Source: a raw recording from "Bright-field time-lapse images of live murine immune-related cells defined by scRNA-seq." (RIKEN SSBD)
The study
The depositors filmed single live mouse cells, then isolated each with an automated cell picker and profiled it by single-cell RNA sequencing, which gave its type. One set covers three cell lines (T cell, leukemia, hematopoietic progenitor); another covers primary blood CD4+ T, CD8+ T and B cells.

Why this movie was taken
It is one of many recordings in a collection pairing label-free movies with sequencing-defined cell types, and was not chosen for a particular event. This cell was assigned to the leukemia line; the file name suggests the three lines were imaged as a mixture. Greyscale bright field, one focal plane, Nikon Ti2-E inverted microscope, 20x objective. There is no reporter: brightness is optical contrast and depends on focus. 30 frames, 1 min apart, 0 to 29 min. The field is a 32 x 32 µm crop, apparently re-centred on the cell in each frame (inferred), so travel across the dish cannot be read. The 100 x 100 px frames were enlarged 4x (0.08 µm per pixel as shown), with one fixed contrast; no frames were dropped or averaged. No treatment or control is recorded; medium, temperature and substrate are unknown.

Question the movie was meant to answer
What do the outline, size and internal bright-field texture of this cell look like, and do they change over 29 min?

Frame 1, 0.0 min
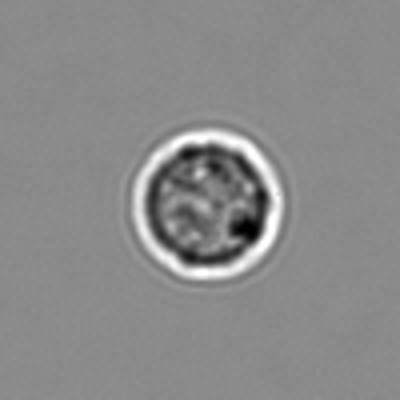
This is a single mouse leukemia cell, a blood-lineage cell that grows in suspension, identified afterwards by its transcriptome. Cells like this typically carry a large nucleus in a thin shell of cytoplasm packed with mitochondria, vesicles and lipid droplets. Under the plasma membrane, an actin-myosin cortex pulls against internal pressure. Cortical tension rounds an unattached cell, while local weakening or actin polymerisation would produce blebs, ruffles or a leading edge. With no label or recorded treatment, the movie asks how stable this cell's shape, size and internal organisation are over half an hour, and so what its unstained appearance can say about its type.

At the start the cell is rounded and unpolarised, about 10 to 12 µm across, with no uropod, lamellipodium or cleavage furrow. Its continuous refractile edge suggests an intact membrane, although bright field alone cannot prove viability. Shallow undulations along the margin probably reflect small ruffles or uneven cortical tension. The interior is mottled by organelles and perhaps chromatin, but no nuclear boundary can be drawn with confidence. One compact, strongly contrasting body lies against the cortex on one side; it could be a lipid droplet, a vacuole or an organelle cluster, and its contrast depends on focus.

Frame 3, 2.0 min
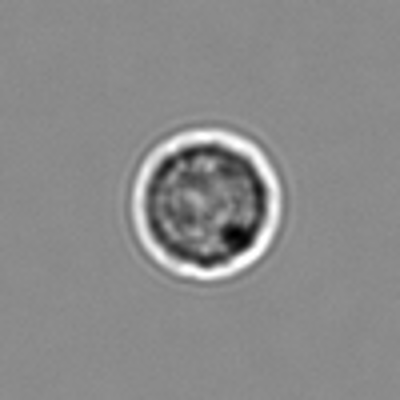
The cell holds its rounded, unpolarised form while it turns slightly and its contents shift, as expected if cortical tension balances internal pressure in a loosely attached cell. Its diameter stays about the same, so there is no sign of swelling, shrinkage or spreading. The margin's shallow undulations change shape and partly turn with the cell without growing into a bleb or protrusion, which favours small fluctuations in cortical tension or surface folds.

The compact body persists in all three frames and stays beside the cortex, so it is a real structure. It shifts roughly 1 µm along the margin, about 15° around the cell, mostly in the second minute. Rotation probably explains much of this: the interior texture and the rim turn the same way by about 10° on average. The turn is uneven, though, larger on one side of the interior than on the other, so tilt or internal movement must contribute too. Smaller granules rearrange or lose contrast, probably through cytoplasmic motion combined with passage through the focal plane.

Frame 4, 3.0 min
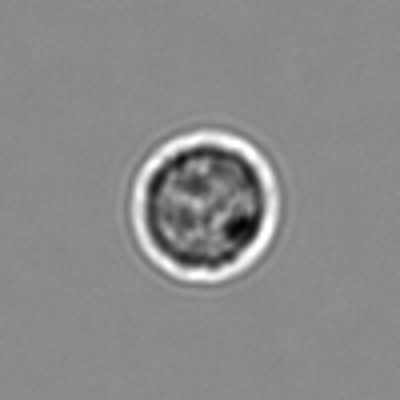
The cell turns back slightly as a whole, still rounded, at constant size and without polarity. The interior turns by about 6° on average and the rim and margin by about 11°, opposite to the turn of the first two minutes, which suggests that a loosely attached cell is rocking rather than being driven one way. The compact body moves about 1 µm along the cortex in the same sense, roughly 15 to 20° around the cell, and looks more elongated, as if seen from a slightly different angle or made of more than one part.

Rigid rotation in the focal plane explains a good part of the body's step but not all of it. The body goes farther than the rest of the interior, and the pale streak beside it does not follow. Intracellular movement, or a tilt that brings other depths into focus, would account for the difference. Broader dense patches stand out in the interior, perhaps organelle clusters or nuclear chromatin, though a small focus change could also bring them out. The margin's undulations remain shallow, with no bleb or protrusion forming.

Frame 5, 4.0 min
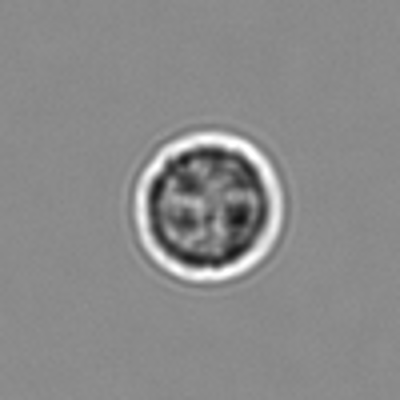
The cell keeps its diameter and rounded, unpolarised form while its contents move independently of its surface. The compact body shifts about 1 µm and now lies inward of the cortex, with a paler strip between them, so it is probably not firmly anchored there. It also looks rounder and less contrasting, which could mean that it has moved in depth, turned, or partly separated from neighbouring material.

A dense patch in the opposite half moves outward by roughly half a micrometre, while another beside it barely moves, and a shallow notch in the margin keeps almost the same place. That further weakens simple in-plane rotation of the whole cell and favours intracellular movement, by motors or passive cytoplasmic mixing, though tilt or focus change could contribute.

Elsewhere the margin gains a small indentation, perhaps a surface fold or locally uneven cortical tension. It is too slight to call a furrow or the start of polarisation.

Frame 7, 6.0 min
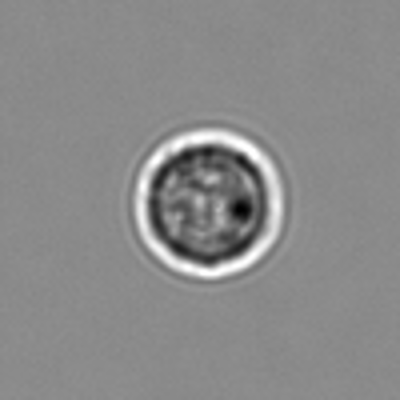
The compact body slows down inside a cell that stays rounded and constant in diameter. The body, which had moved about 1 µm in each of the minutes ending at 3 and 4 minutes, now ends only about half a micrometre from its 4-minute position. It moves slightly outward, then back along the cortical side. Such uneven movement argues against steady rotation and fits intermittent transport or a crowded, confining cytoplasm. The slowing is local, because the texture in the rest of the cell changes strongly, especially between 5 and 6 minutes.

The body also regains strong contrast as a discrete, rounded structure about 1.5 µm across, so its earlier paling was probably a change in depth rather than dispersal. A droplet or dense granule now seems more likely than a loose organelle cluster, though bright field cannot identify it. The broad dense patches opposite it break into finer texture; organelles may have moved, but a small tilt or focus shift could also explain both changes.

At the margin, the notch softens and a slight indentation elsewhere gives way to a blunt corner. These reversals fit small cortical fluctuations, with no bleb or polarity.

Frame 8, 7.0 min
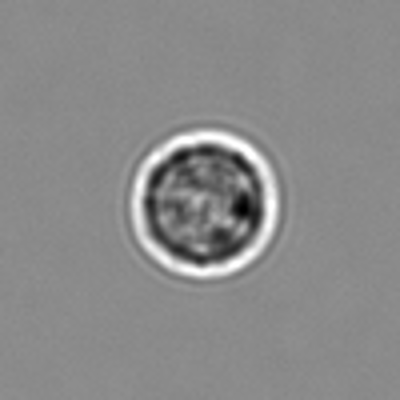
The cell holds its diameter and rounded, unpolarised form while the compact body drifts back toward the cortex. Measured from the cell's centre, the body moves outward by nearly half a micrometre with little change in angle. It now merges with the dense rim and looks elongated along the margin. It may have been pressed against the cortex, or tilt may be overlapping it with other material there. A mostly radial shift does not fit simple in-plane rotation. Together with the earlier inward move, it suggests the body is confined near the cell edge but not firmly tethered.

A second, fainter dense patch about 3 µm away gains contrast almost in place, while a pale patch elsewhere in the interior fades. Material is therefore probably changing depth as well as position, although a slight focus shift could do the same.

The blunt corner of the margin persists, slightly displaced, and a shallow indentation deepens elsewhere. Both remain within the range of small cortical fluctuations, with no bleb forming.

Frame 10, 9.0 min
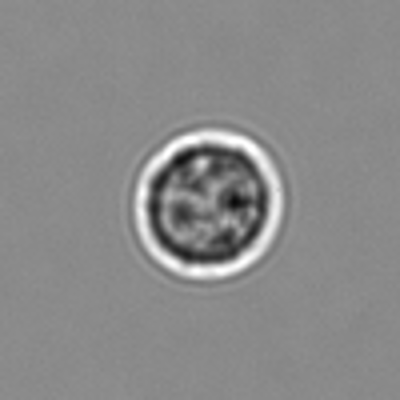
The compact body leaves the cortex and moves deeper into the cell, so the 7-minute suggestion that it is confined near the edge now looks too strong. It moves inward by roughly 0.4 µm in each minute, ending a little over 2 µm from the cell's centre. Its sideways drift reverses between the two steps. The neighbouring dense patch briefly merges with the rim, then separates again, ending at nearly its original angle and slightly farther out. Simple in-plane rotation cannot produce these different paths; motor-driven transport or cytoplasmic mixing could, although a tilt remains possible.

The body is sharp and round at 8 minutes, then paler and diffuse around a dark core, while a broad dense patch across the cell strengthens. This probably reflects changes in depth, or a small focus shift, rather than dispersal.

The cell keeps its diameter. Its blunt corner flattens while other edges become more angular, suggesting cortical remodelling without a bleb or polarity.

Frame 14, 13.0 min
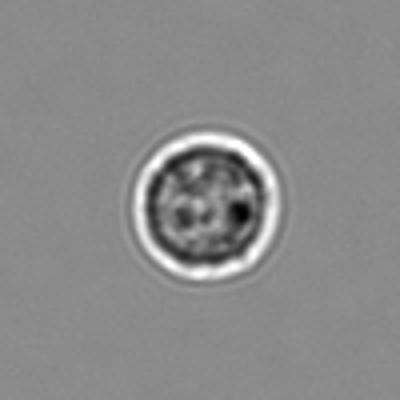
The cell keeps its diameter and unpolarised form, while the compact body reverses direction and returns toward the cortex. It creeps inward until 11 minutes, to about 1.7 µm from the cell's centre, then moves outward by nearly 1 µm in one minute and roughly half a micrometre sideways in the next. This slow-then-fast path fits intermittent transport or sudden release in a crowded cytoplasm, though a tilt could contribute. The body also goes from small and sharp to lobed, then broad and very dense. A depth change probably explains this better than growth; overlap with nearby material is also possible.

Across the cell, a broad dense patch resolves into two bodies that hold their places from 12 to 13 minutes while the compact body shifts. These could be chromatin clumps, nucleoli or organelles.

The cortex briefly folds into a notch beside a slight bulge at 11 minutes, then smooths there as small indentations appear elsewhere. These are probably local tension fluctuations or folds; none becomes a sustained bleb.

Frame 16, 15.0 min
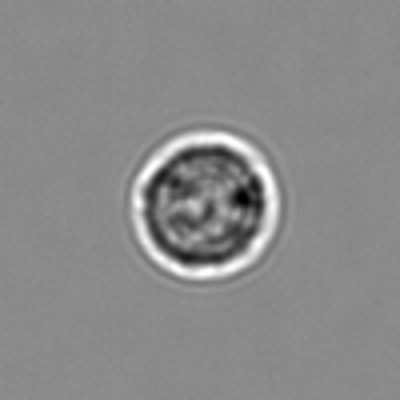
The cell again turns slightly as a whole, still rounded and at constant diameter. The dense and pale patches across the cell, the rim and a blunt corner of the margin shift around the centre in the same sense, by about 4° in the first minute and 6 to 8° in the second. Slow rolling of a loosely attached cell, perhaps pushed by fluid, would explain this common motion better than motors acting on each structure.

The compact body slides along the inner side of the cortex in the same sense, about 3 µm from the centre. It covers about 15° in the first minute, far more than the cell's turn, and about 5° in the second, when it nearly keeps pace. Its first step is therefore mostly its own, through transport, local cytoplasmic flow or tilt, and its second may be simple carriage.

The two rounded bodies opposite become a broad streak and a curved patch, so tilt or internal mixing probably contributes. The compact body narrows again, which favours a depth change or overlap over growth at 13 minutes. A small new notch in the cortex near it remains within the usual surface fluctuations.

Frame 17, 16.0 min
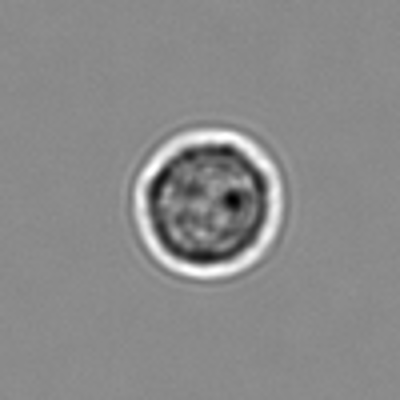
The compact body moves inward again while the cell stays rounded and constant in diameter, so the shared turning of the last two minutes has not continued. It travels about 1.1 µm almost straight toward the centre, from roughly 3 to 2 µm out, with hardly any change in angle, and cytoplasm now separates it from the cortex. The dense patches across the cell shift by only about a quarter of a micrometre, so the body's large step does not fit in-plane rotation. A short run of motor-driven transport or release from crowded cytoplasm would explain it; a tilt that carries the body in depth also could.

The body stays very dense and becomes rounder, which again favours one discrete structure. The curved patch near the centre fades and the texture softens, probably from a depth or focus change.

Near the body, the small cortical notch opens into a flatter edge between two blunt corners, and the corner on the opposite side sharpens. Cortical tension is probably redistributing, without a bleb or polarity.

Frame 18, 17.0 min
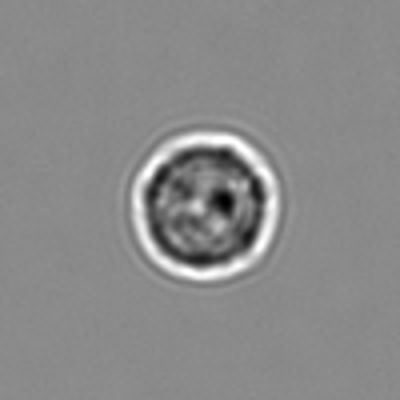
The compact body keeps moving toward the cell's centre, but more slowly, while the cell stays rounded and constant in diameter. It covers about half a micrometre this minute, less than half its previous step, and ends about 1.5 µm from the centre, slightly deeper than its 11-minute position. Two pale patches, one beside the body and one near the centre, strengthen almost in place, and the upper of the two dense patches opposite elongates outward while the lower one hardly moves. These mismatched paths again rule out simple in-plane rotation; slowing transport or cytoplasmic mixing fits better, though tilt could contribute.

The body widens from about 1.5 to 2 µm and becomes teardrop-shaped. As at 13 minutes, overlap with nearby material or a depth change is more likely than growth. Contrast sharpens across the interior too, so a small focus shift may play a part.

The flattened edge between two blunt corners near the body persists, and another stretch of margin flattens, probably through uneven cortical tension; no bleb or polarity appears.

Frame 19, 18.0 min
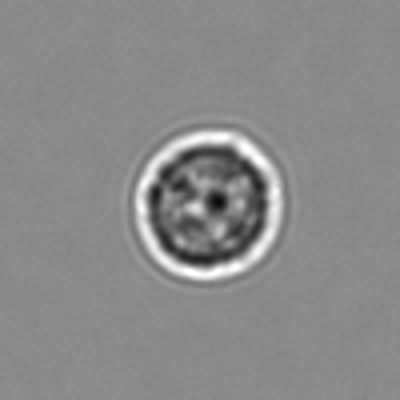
The compact body continues toward the middle of the cell, now on its third inward minute, and reaches its deepest position so far, about 0.7 µm from the centre. It covers roughly 0.7 µm, so the slowing at 17 minutes was only temporary. Dynein transport toward the centrosome could drive such a run, but the pale and dense patches nearby also shift in broadly the same direction relative to the outline, by about 0.2 to 0.5 µm. That shared component suggests a slight roll or tilt, with the body's larger step reflecting its own movement or a different depth. If a large nucleus fills the middle, the body probably lies above or below it, or in a nuclear fold.

The body loses its teardrop tail and returns to a round form about 1.6 µm wide, supporting overlap or a depth change over growth.

The cell keeps its diameter. Its flattened edge dips slightly and a small indentation marks the opposite margin, consistent with cortical fluctuation; no bleb or polarity appears.

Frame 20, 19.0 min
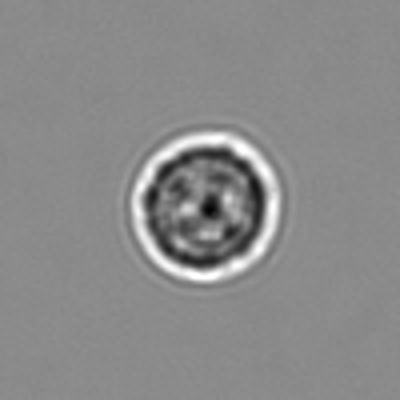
The compact body nearly completes its path to the middle of the cell, which stays rounded and at constant diameter. It moves about half a micrometre this minute and ends roughly 0.4 µm from the projected centre, so four successive inward steps have carried it about 2.8 µm from beneath the cortex along a nearly straight path. Its earlier steps showed no preferred direction, so such a run stands out, although one run cannot exclude chance in an undirected path. Dynein transport toward a centrally projected centrosome would give the right direction. The net speed, only about 0.01 µm/s, is far below the roughly 2 µm/s of dynein-driven phagosomes (PMC4752818), so the run would have to consist of brief pulls with long pauses; slow movement of the surrounding cytoplasm would fit as well. Rolling out of the focal plane remains a rival: the pale patch beyond the body shifts by a similar amount in the same direction, while dense patches nearer the edge move less, as expected if the central structures lie above the cell's midplane. However, the pale patch on the other side shifts slightly differently, so neither explanation is complete.

The body regains a short tail, pointing back along its path, which could be trailing material or overlap with another structure. A dense patch near the cortex also sharpens, perhaps through a depth change.

Shallow dips in the margin persist from 18 minutes and deepen slightly, probably as cortical folds, without a bleb or polarity.

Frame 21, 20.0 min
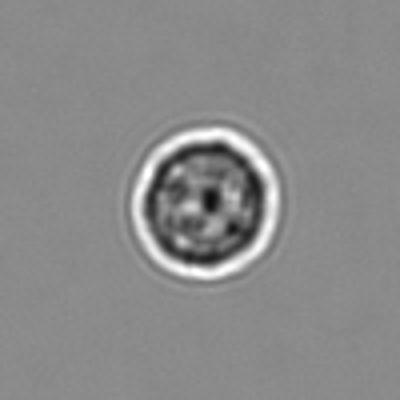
The cell turns by about 5 to 6° as a whole just as the inward run of the compact body ends, still rounded and constant in diameter. Dense and pale patches on both sides of the cell, the rim and the margin shift around the centre in the same sense, which a slow roll of a loosely attached cell would produce. The movement of two patches on one side, roughly opposite to that of the body, is part of this turn.

The compact body turns back along its path. Relative to the outline it moves about 0.4 µm toward the side it came from, ending roughly 0.6 µm from the projected centre. In-plane rotation would hardly move a body this central, so its reversal needs something more: reversible transport, cytoplasmic mixing, or a tilt out of the focal plane.

The body becomes an upright oval about as long as the earlier body plus its tail. The tail may have been a second part of it, and its realignment could account for some of the apparent reversal. A broad dense patch splits into smaller clumps, and the patch near the cortex becomes rounder, probably through depth changes.

Two dips in the margin soften, as transient cortical folds would, while a flat stretch across the cell deepens slightly and the main blunt corner stays. No furrow forms.

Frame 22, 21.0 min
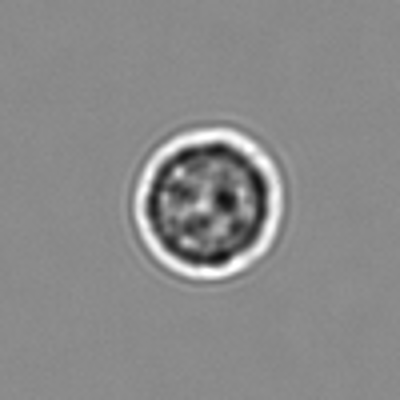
The compact body speeds up on its way back toward the cortex, while the cell stays rounded and constant in diameter. Relative to the outline it moves about 0.9 µm, more than twice the previous step, and ends roughly 1.4 µm from the projected centre on the side it originally came from.

A pale patch beside the centre, probably the same one as before, shifts almost as far in the same direction. Patches nearer the edge move only about 0.3 µm or less, and the dense one near the cortex holds its place while fading. Large central and small peripheral shifts fit a slight roll out of the focal plane if the central structures lie above or below the midplane. Movement of the nucleus or a block of cytoplasm together could look the same, but transport of the body alone would not move the pale patch.

The upright oval becomes rounder, consistent with tilting or rearrangement of its parts. Two shallow dents in the margin sharpen, probably as cortical folds, with no bleb or polarity.

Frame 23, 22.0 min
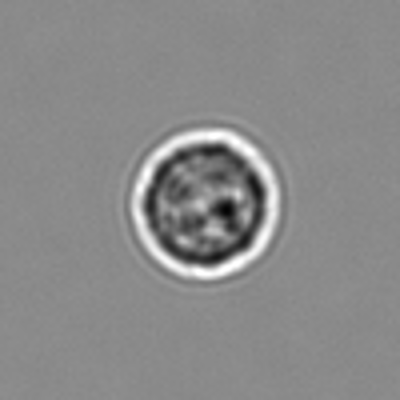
The compact body changes course, moving around the cell's middle rather than straight back toward the cortex, while the cell stays rounded and constant in diameter. It covers about 0.8 µm again, mostly sideways, sweeping roughly 30° around the projected centre and ending about 1.7 µm from it. The pale patch beside the centre hardly moves. That weakens the idea from 21 minutes that body and patch travel together as one block, and favours independent transport or local cytoplasmic flow. Dense patches on the opposite side turn the same way by only about 5 to 10°, so a slight roll may still add to the motion.

The body now lies almost against a smaller dense patch that stays nearly in place, and it gains a short inward tail, probably from overlap or tilting parts. A new dense streak appears nearby as a pale spot near the cortex fades, suggesting depth changes.

One dent in the margin smooths while another broadens beside a blunt corner, as expected of passing cortical folds.

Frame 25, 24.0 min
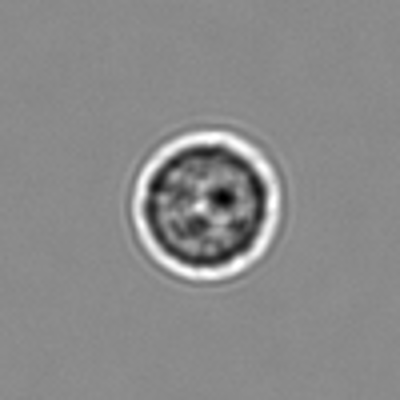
The compact body reverses again within the rounded cell, whose diameter stays constant. It moves almost 1 µm inward by 23 minutes, then about 1.2 µm outward and sideways by 24 minutes. It ends about 1.6 µm from the projected centre, near its starting radius but about 35° around.

The pale patch beside the centre and a dense patch below it also shift one way and then back, by smaller amounts. Such shared rocking suggests a slight roll, or movement of a central block such as the nucleus, so the 22-minute note favoured independent transport too strongly. A dense patch farther out does not follow, and the body's sideways step exceeds the central patch's, so some internal rearrangement probably adds to it.

The body separates from its small dense neighbour and becomes rounder, supporting their being distinct structures that had overlapped.

A small notch appears in the margin opposite the body and persists, with paler material interrupting the dense rim beneath it. This is probably a cortical fold; no furrow or bleb develops.

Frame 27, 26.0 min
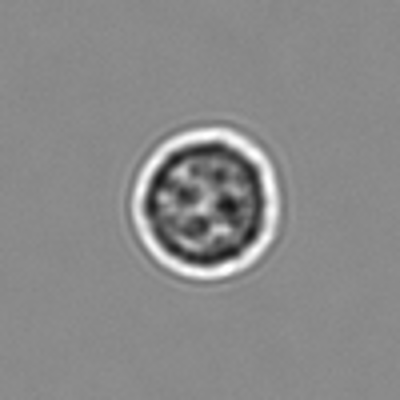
The compact body drifts steadily around the cell's interior without heading for the cortex or the middle, while the cell stays rounded and its diameter essentially constant. It covers about half a micrometre in each minute, first partly outward and then almost entirely sideways, and ends about 1.8 µm from the projected centre. Its angle changes by roughly 25 to 30°, but the dense patch across the cell hardly turns, and the patch below the centre shifts outward by about half a micrometre in the last minute. The rocking suggested at 24 minutes therefore does not continue clearly, and independent transport or cytoplasmic mixing fits better.

The body is sharp and round at 25 minutes, then paler with a short outward tail, while other dense clumps become more distinct. A tilt, depth change or small focus shift probably explains this better than dispersal.

The notch seen at 24 minutes smooths out, supporting a passing cortical fold. By 26 minutes the margin nearest the body has flattened between two blunt corners, probably from uneven cortical tension.

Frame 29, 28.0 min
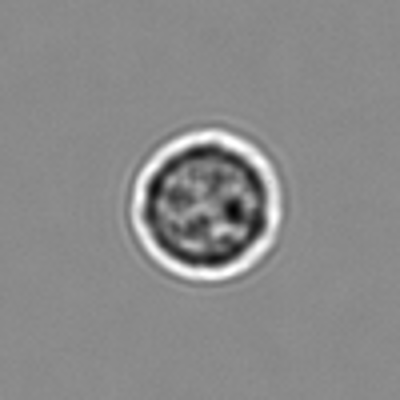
The cell appears to turn slightly as a whole in the second minute, after the compact body has moved largely on its own. The cell stays rounded and constant in diameter. Continuing its sideways drift, the body first covers about 0.8 µm, roughly 25° around the projected centre, while the patches elsewhere turn little or inconsistently. That favours transport or local cytoplasmic flow. It then swings back by about 15° and slightly outward, ending a little over 2 µm from the centre. The dense patch below the centre, the pale patch beside it and a blunt corner of the margin turn the same way by roughly 10°, whereas the patch across the cell hardly does. A small roll plus internal rearrangement fits this better than either alone.

The body broadens into a teardrop, then becomes a dense oval, while other patches fade and fragment, probably through depth or focus changes.

The flattened margin nearest the body rounds out and another stretch flattens, again suggesting transient cortical fluctuations without a bleb or polarity.

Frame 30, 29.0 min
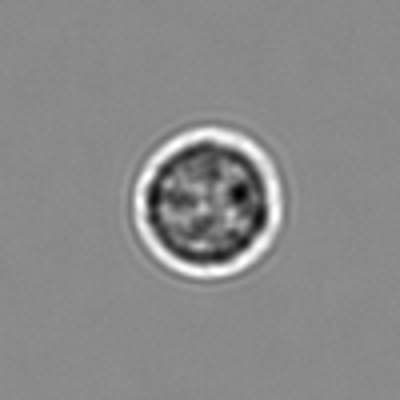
The cell turns as a whole for a second minute, by about 10°, and the compact body moves farther than that turn would carry it. Dense and pale patches on both sides of the cell and the rim shift in the same sense by about 8 to 12°, including the patch across the cell that hardly turned before. The body sweeps about 25 to 30° and outward, roughly 1.3 µm in all, ending about 2.7 µm from the centre. A pale patch beside it may keep pace, so local cytoplasmic flow or tilt is as plausible as motor transport. The body becomes rounder and stays dense, again suggesting one discrete structure.

This turn completes a slow net rotation. Since about 13 minutes the interior texture has turned by roughly 40° in the focal plane, in uneven steps, and the margin's main blunt corner has travelled round with it. Measured in the turning cell, the body now lies about 0.7 µm from its 13-minute place, despite having nearly reached the centre in between. It may therefore have wandered within a confined region on one side of the cell.

The diameter stays constant, and a shallow dip persists on the side nearest the body. Over 29 minutes the cell's size and rounded outline are stable, whereas its internal texture changes from minute to minute. Out-of-plane rolling, organelle movement and focus cannot be fully separated, and no division, sustained blebbing or polarisation appears.

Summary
This leukemia cell behaved as a rounded, unattached-looking cell. Its cortex probably balanced internal pressure, holding size and shape while the contents kept moving. Its diameter stayed about 11.8 µm to the outer refractile edge, varying by only about 2%. Small notches and dents came and went, often within a few minutes, without a sustained bleb, polarity or furrow.

The cell also turned. It rocked by about 10° and part of the way back in the first 3 min, then rotated slowly by roughly 40° in the focal plane between about 13 and 29 min, with the clearest steps at 14–15, 19–20 and 28–29 min. Interior patches and rim turned together, as expected if a loosely attached cell rolls, perhaps pushed by fluid.

One compact dense body was the clearest internal marker. It lay beside the cortex early on, dipped inward by 11 min and returned by 13 min. From 15 to 19 min it moved about 2.8 µm inward, nearly reaching the projected centre. It reversed at 20 min, then wandered, ending about 2.7 µm from the centre. Because it moved much farther than the turn would carry it, transport, cytoplasmic mixing or an out-of-plane tilt must have contributed. One focal plane cannot fully separate these.

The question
The movie answers the descriptive question partly. The outline is nearly circular with shallow irregularities, and size is stable: compare 0, 7, 17, 21 and 29 min. The margin changes only locally. One blunt corner is recognisable from about 3 min to the end and is carried round with the cell after 13 min, so part of the apparent change of outline is rotation. Texture is mottled, with one compact dense body and broader dense and pale patches. It changes from minute to minute, most clearly as the body leaves the cortex (16–19 min) and returns (20–29 min).

How much of the texture change is true reorganisation remains unclear, because rotation, tilt and focus also alter it. No organelle or nuclear boundary can be identified. Nor does this rounded, quiet form mark the cell type: of three other cells from the same leukemia line in this collection, one stays mostly round with small surface irregularities, whereas two repeatedly polarise and put out large protrusions.

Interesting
1. The compact body makes a reversible excursion nearly to the centre (15–21 min). It could be a lipid droplet, lysosome or dense granule. The inward run is nearly straight, but over the whole movie successive steps show no preferred direction, and the path resembles a confined random walk; chance cannot be excluded. The net speed, about 0.01 µm/s, is far below the roughly 2 µm/s of dynein-driven phagosomes (PMC4752818), so a single uninterrupted motor run is unlikely. Active cytoplasmic fluctuations are an alternative: in Jurkat leukemia T cells, inhibiting myosin II reduced the dynamics of organelle-rich features (PMC8508806). Lipid, lysosome and centrosome labels, z-stacks every second, and nocodazole, dynein inhibition or blebbistatin would test this.

2. Dense patches in the opposite half keep a roughly recognisable arrangement at 17, 21 and 29 min while turning with the cell, whereas the body moves by micrometres against them. In the turning cell, the body finishes about 0.7 µm from where it was at 13 min, which hints at confinement to one side. The patches might be chromatin or nucleoli in a slower-moving nucleus. I am fairly sure of the shared turn and the contrast in mobility, and unsure of identity. A live DNA dye with a nucleolar marker and a surface-bound bead, tracked in three dimensions, would separate nuclear rotation, whole-cell rolling and cytoplasmic movement.

3. The margin has two time scales. Small dents can fade within a minute or two, as at 19–20 min, without becoming blebs, while the main blunt corner lasts more than 20 min. The first could reflect actomyosin turnover or membrane folds; the second suggests a stable local cortex. Confidence is moderate, because rolling can also hide dents. Imaging F-actin, myosin and membrane every few seconds, with and without myosin or actin inhibitors, would show which drives them.

